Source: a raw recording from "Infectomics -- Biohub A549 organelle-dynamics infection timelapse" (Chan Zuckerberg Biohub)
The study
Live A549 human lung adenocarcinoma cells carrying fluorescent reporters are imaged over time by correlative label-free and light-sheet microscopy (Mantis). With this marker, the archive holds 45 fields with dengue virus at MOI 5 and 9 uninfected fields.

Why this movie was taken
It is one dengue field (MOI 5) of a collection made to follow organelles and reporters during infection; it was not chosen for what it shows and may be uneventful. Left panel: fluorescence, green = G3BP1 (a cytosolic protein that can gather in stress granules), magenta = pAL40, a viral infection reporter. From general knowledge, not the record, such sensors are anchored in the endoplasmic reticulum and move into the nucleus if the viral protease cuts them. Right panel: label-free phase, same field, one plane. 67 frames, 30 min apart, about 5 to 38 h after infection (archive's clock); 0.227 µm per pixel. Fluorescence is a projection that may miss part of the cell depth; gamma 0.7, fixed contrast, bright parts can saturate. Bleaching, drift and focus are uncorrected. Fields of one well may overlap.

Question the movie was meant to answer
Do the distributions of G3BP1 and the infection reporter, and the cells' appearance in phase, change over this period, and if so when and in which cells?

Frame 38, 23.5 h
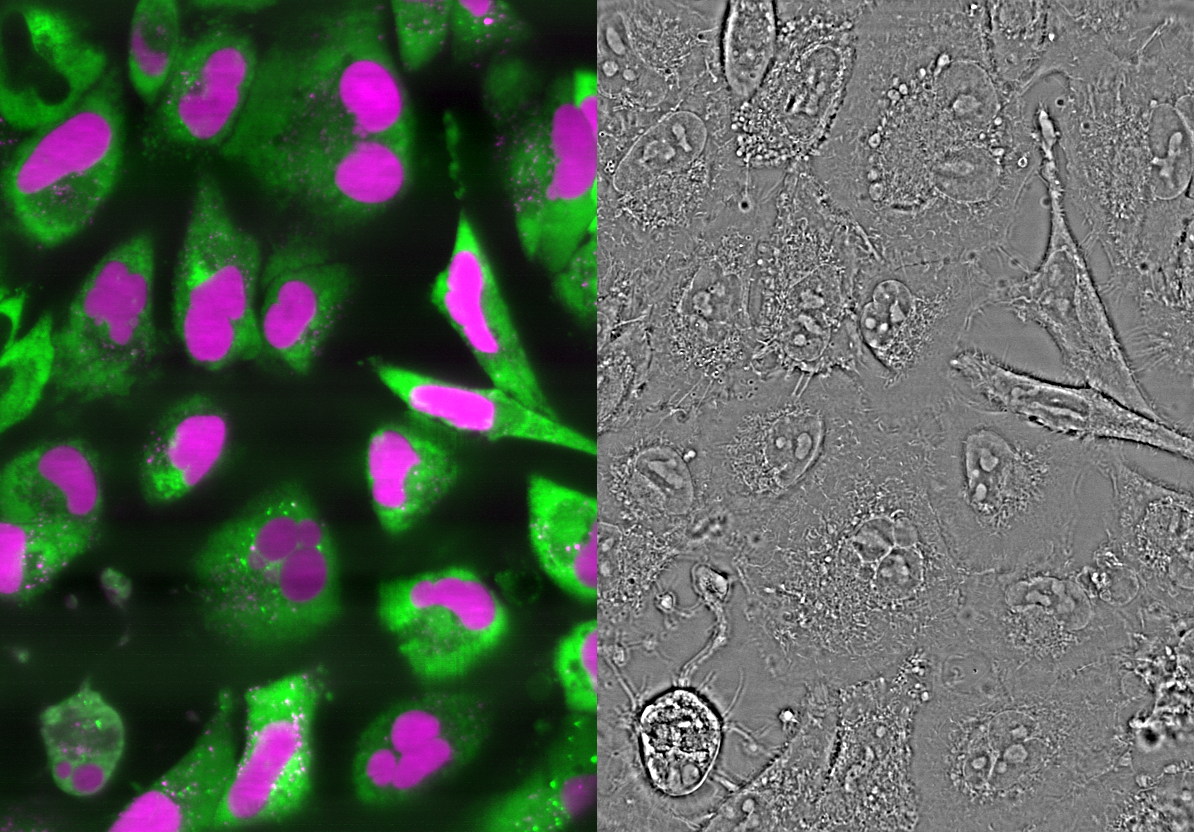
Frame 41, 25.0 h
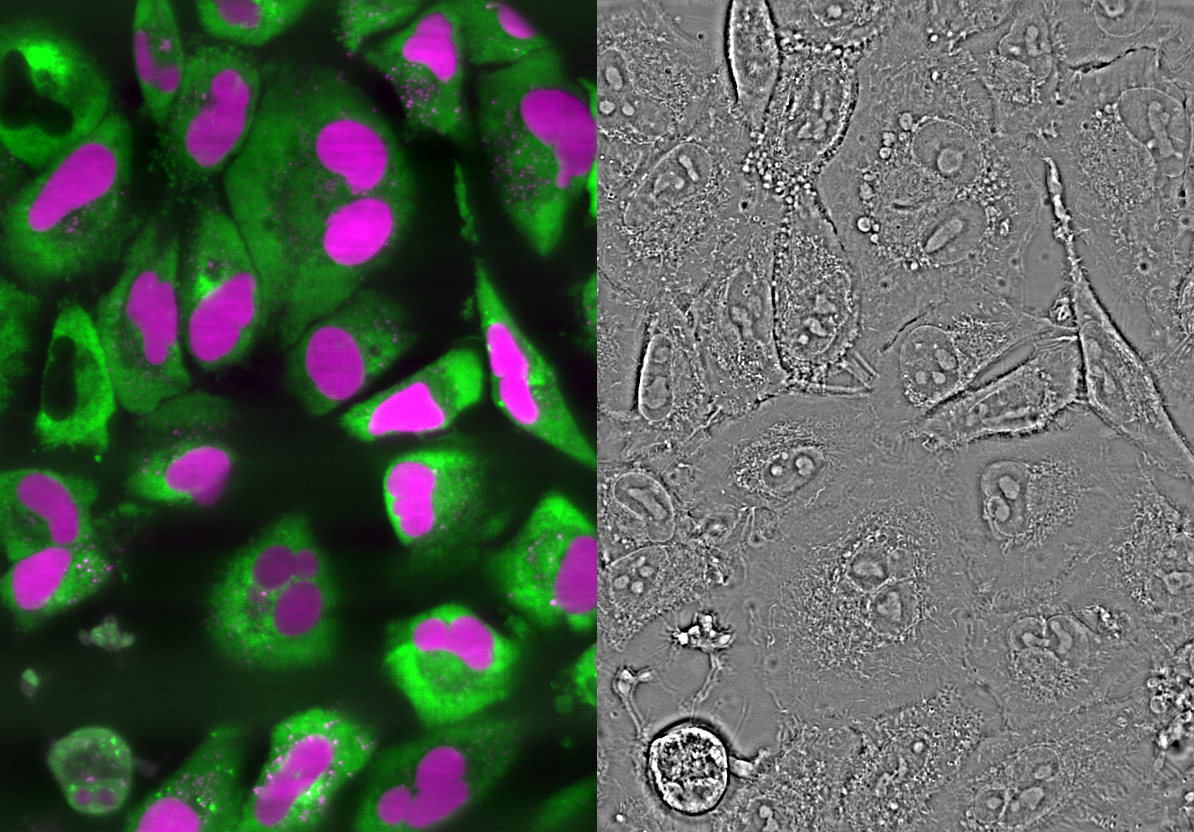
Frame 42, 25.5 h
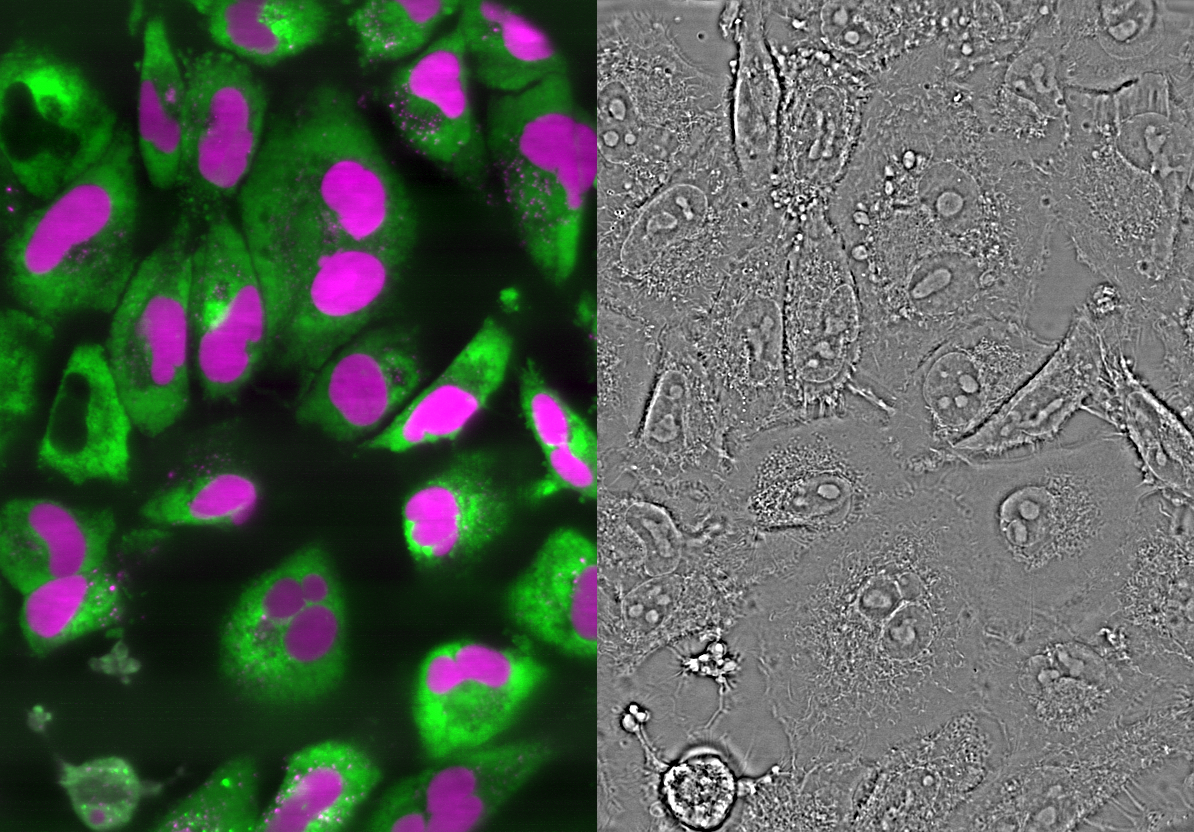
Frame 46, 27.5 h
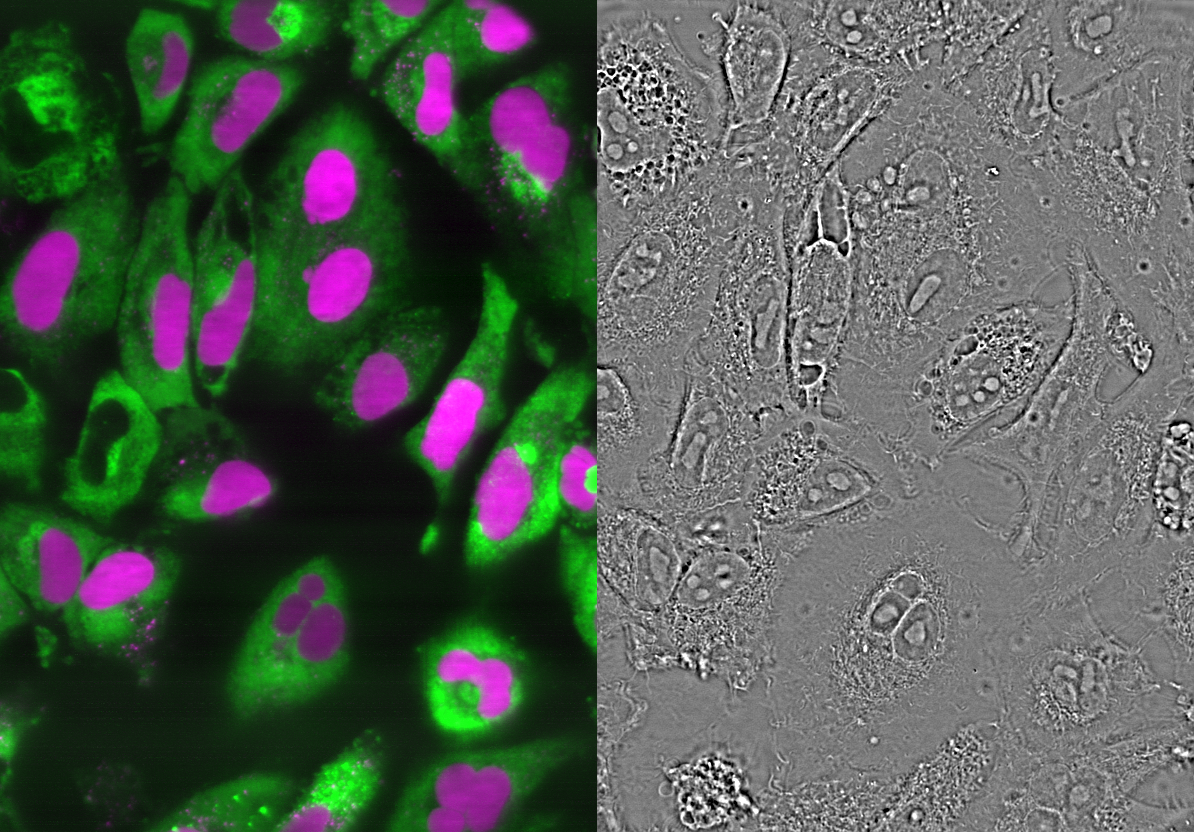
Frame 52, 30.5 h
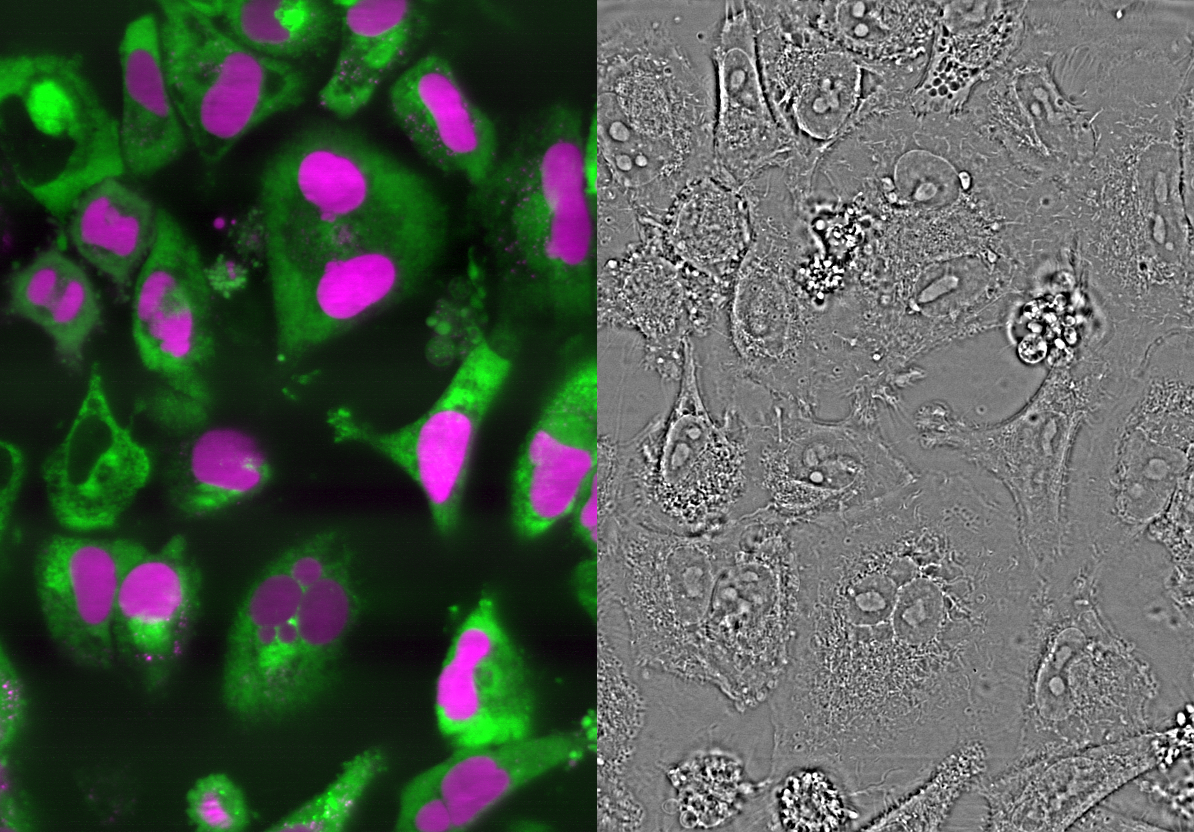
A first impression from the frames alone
Single soft juxtanuclear G3BP1 patch, distinct from granules, recurs in several cells including one with no usable reporter. Seen: G3BP1 gathers in one broad, soft-edged patch per cell beside the nucleus, lasting hours, while granules are small, scattered and faster to turn over. The nucleus is often dented there. No comparable patch is evident at 5-10 h. Established: flavivirus replication membranes build up near the nucleus, and G3BP1 and related RNA-binding proteins can associate with flaviviral RNA. Inference: the patch may be G3BP1 held at a replication or assembly zone, and so a readout of infection in cells that express too little pAL40 to score. Thicker cytoplasm around the centrosome or Golgi is the main alternative.

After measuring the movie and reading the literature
Stress-granule protein pools beside nucleus in dengue-infected wells
In some cells of all three dengue wells examined, a stress-granule protein gathered for hours into one soft patch beside the nucleus, a form scored in 78 of 149 bright-spot images from late dengue movies but only 1 of 29 from late uninfected movies.

What would settle the cause is missing: no viral, ER or Golgi stain and no inert cytosolic protein was imaged. What follows is a confirmed pattern with an inferred cause.

In uninfected A549 cells G3BP1 is nearly even through the cytoplasm, as it is in the dengue movie during the first hours. Later, in some dengue cells, it gathers into one broad soft patch against the nucleus and stays for hours. All five cells named by the first reader show it.

The pattern exceeds noise. Late dengue fields gave 6.0-8.2 strong local maxima per 10^4 µm2 of cell, uninfected fields 0.55-1.34; midway the groups nearly touched and early they overlapped. A cruder detector showed no difference. In label-hidden scoring 78 of 149 late dengue crops were soft juxtanuclear patches against 1 of 29 uninfected; counting doubtful ones, 82 against 5. Crops repeat cells, I had seen the movies beforehand, and all uninfected fields come from one well. The pattern appears in 3 of 3 dengue movies opened.

Bleed-through is unlikely: the reporter-dark cell has no magenta signal at its patch. Thickness is unlikely to suffice but is not excluded. The projection may miss depth and saturate, so it can distort contrast; it does not easily explain the difference between conditions shown identically.

Patch endings vary. Of five A3 patches followed, two fell from about 5 to 2 times the cell median within one 30-minute step as granules were seen, one dimmed with granules but persisted, one faded slowly, one was lost with its cell. Four patches followed in B1 and A2 faded slowly, turned mottled or persisted. Spot counts support the switch only weakly, and summed green fell 18-27%, so loss from the projected depth is possible. Whether patch protein feeds the granules is untested; a field-wide stress near frame 57 could cause both.

The best explanation, inferred, is G3BP1 enriched at dengue's perinuclear membrane zone. Nearest in print, Zika infection moves G3BP1 to dsRNA and replication complexes in fixed cells (PMC6613768); dengue replicates in perinuclear compartments (PMC10754076) and its RNA colocalises with G3BP1 (PMC4081823). An inclusion or passive trapping among membranes remains the main rival. Left as new is the live dengue time course; its use to call infection in reporter-dark cells rests on one cell. The record has no paper.

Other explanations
1) Thicker cytoplasm at centrosome or Golgi, including infection-driven rounding: 10%. Against: 1/29 late uninfected crops (5/29 with maybes), contrast 2-4x, two abrupt losses with the cell still in place. Not excluded without an inert protein.
2) Aggresome- or autophagy-like inclusion, or tagged G3BP1 trapped among gathered membranes without viral RNA: 20%. For: perinuclear, dented nuclei, a hollow centre in an A2 cell, vacuolated cells. Against: two fast losses suggest exchangeable protein.
3) Clustered stress granules: 7%. For: mottled patches with nearby granules in B1. Against: soft, broad form distinct from sharp granules.
4) Bleed-through: 1%. Against: the reporter-dark cell has a black magenta channel; in the left cell reporter puncta ring the patch.
5) Well effect rather than virus: 2%. All uninfected fields are from A1, but dengue wells rarely show patches early (2/23 crops).
Display and projection: the projection could exaggerate a tall patch or lose one that leaves the captured depth; the 18-27% fall in summed green fits that for the abrupt losses. It does not readily explain the dengue/uninfected difference under identical display. Bright patches may saturate, which makes contrasts lower bounds.

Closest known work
Nearest: PMC6613768 (opened): ZIKV, fixed Huh7; G3BP1 diffuse in mock, colocalised with dsRNA, some NS5 and E, and present in replication-complex fractions (text and captions of Figs 5-6, figures not viewed). Left as new: dengue, living A549 cells, time course of one large patch per cell.
PMC10754076 (passages opened): live ER gathering into perinuclear main replication compartments for ZIKV, and DENV replicating in them. Same site and form; no hit for G3BP or stress granule.
PMC4081823 (passages opened): G3BP1 colocalises with DENV-2 RNAs, fixed at 24 h, including scattered sfRNA puncta (Fig S6 caption).
PMC8857493 (passages opened): JEV; G3BP puncta overlap dsRNA and lie beside NS3-positive convoluted membranes under VCP inhibition.
PMC10830107 (passages opened): G3BP1-dependent viral RNA condensation correlates with disrupted replication organelles; G3BP1 excluded from the SARS-CoV-2 organelle.
PMC5225315 (passages opened): DENV in Huh7; no or few sporadic stress granules.
Not opened, abstract openings only: PMC12282152 (arterivirus recruits G3BP1), PMC13387004 (HCV, G3BP1 on lipid droplets yet able to form stress granules).

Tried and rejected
Local-median detector: swamped by cell edges, did not separate conditions; its slow first version returned nothing. Sheet at ratio >1.4: mostly thick edges. Spot tracking in fixed boxes: failed first, then gave only weak support. Not done: last 28 shuffled crops, counts per cell, fraction of cells ever forming a patch, nuclear dent frequency, the other two dengue movies and one uninfected movie. Withdrawn from my first draft: three cells switching, 30-37 spots as the whole 'after' range, and any claim that saturation plays no part.

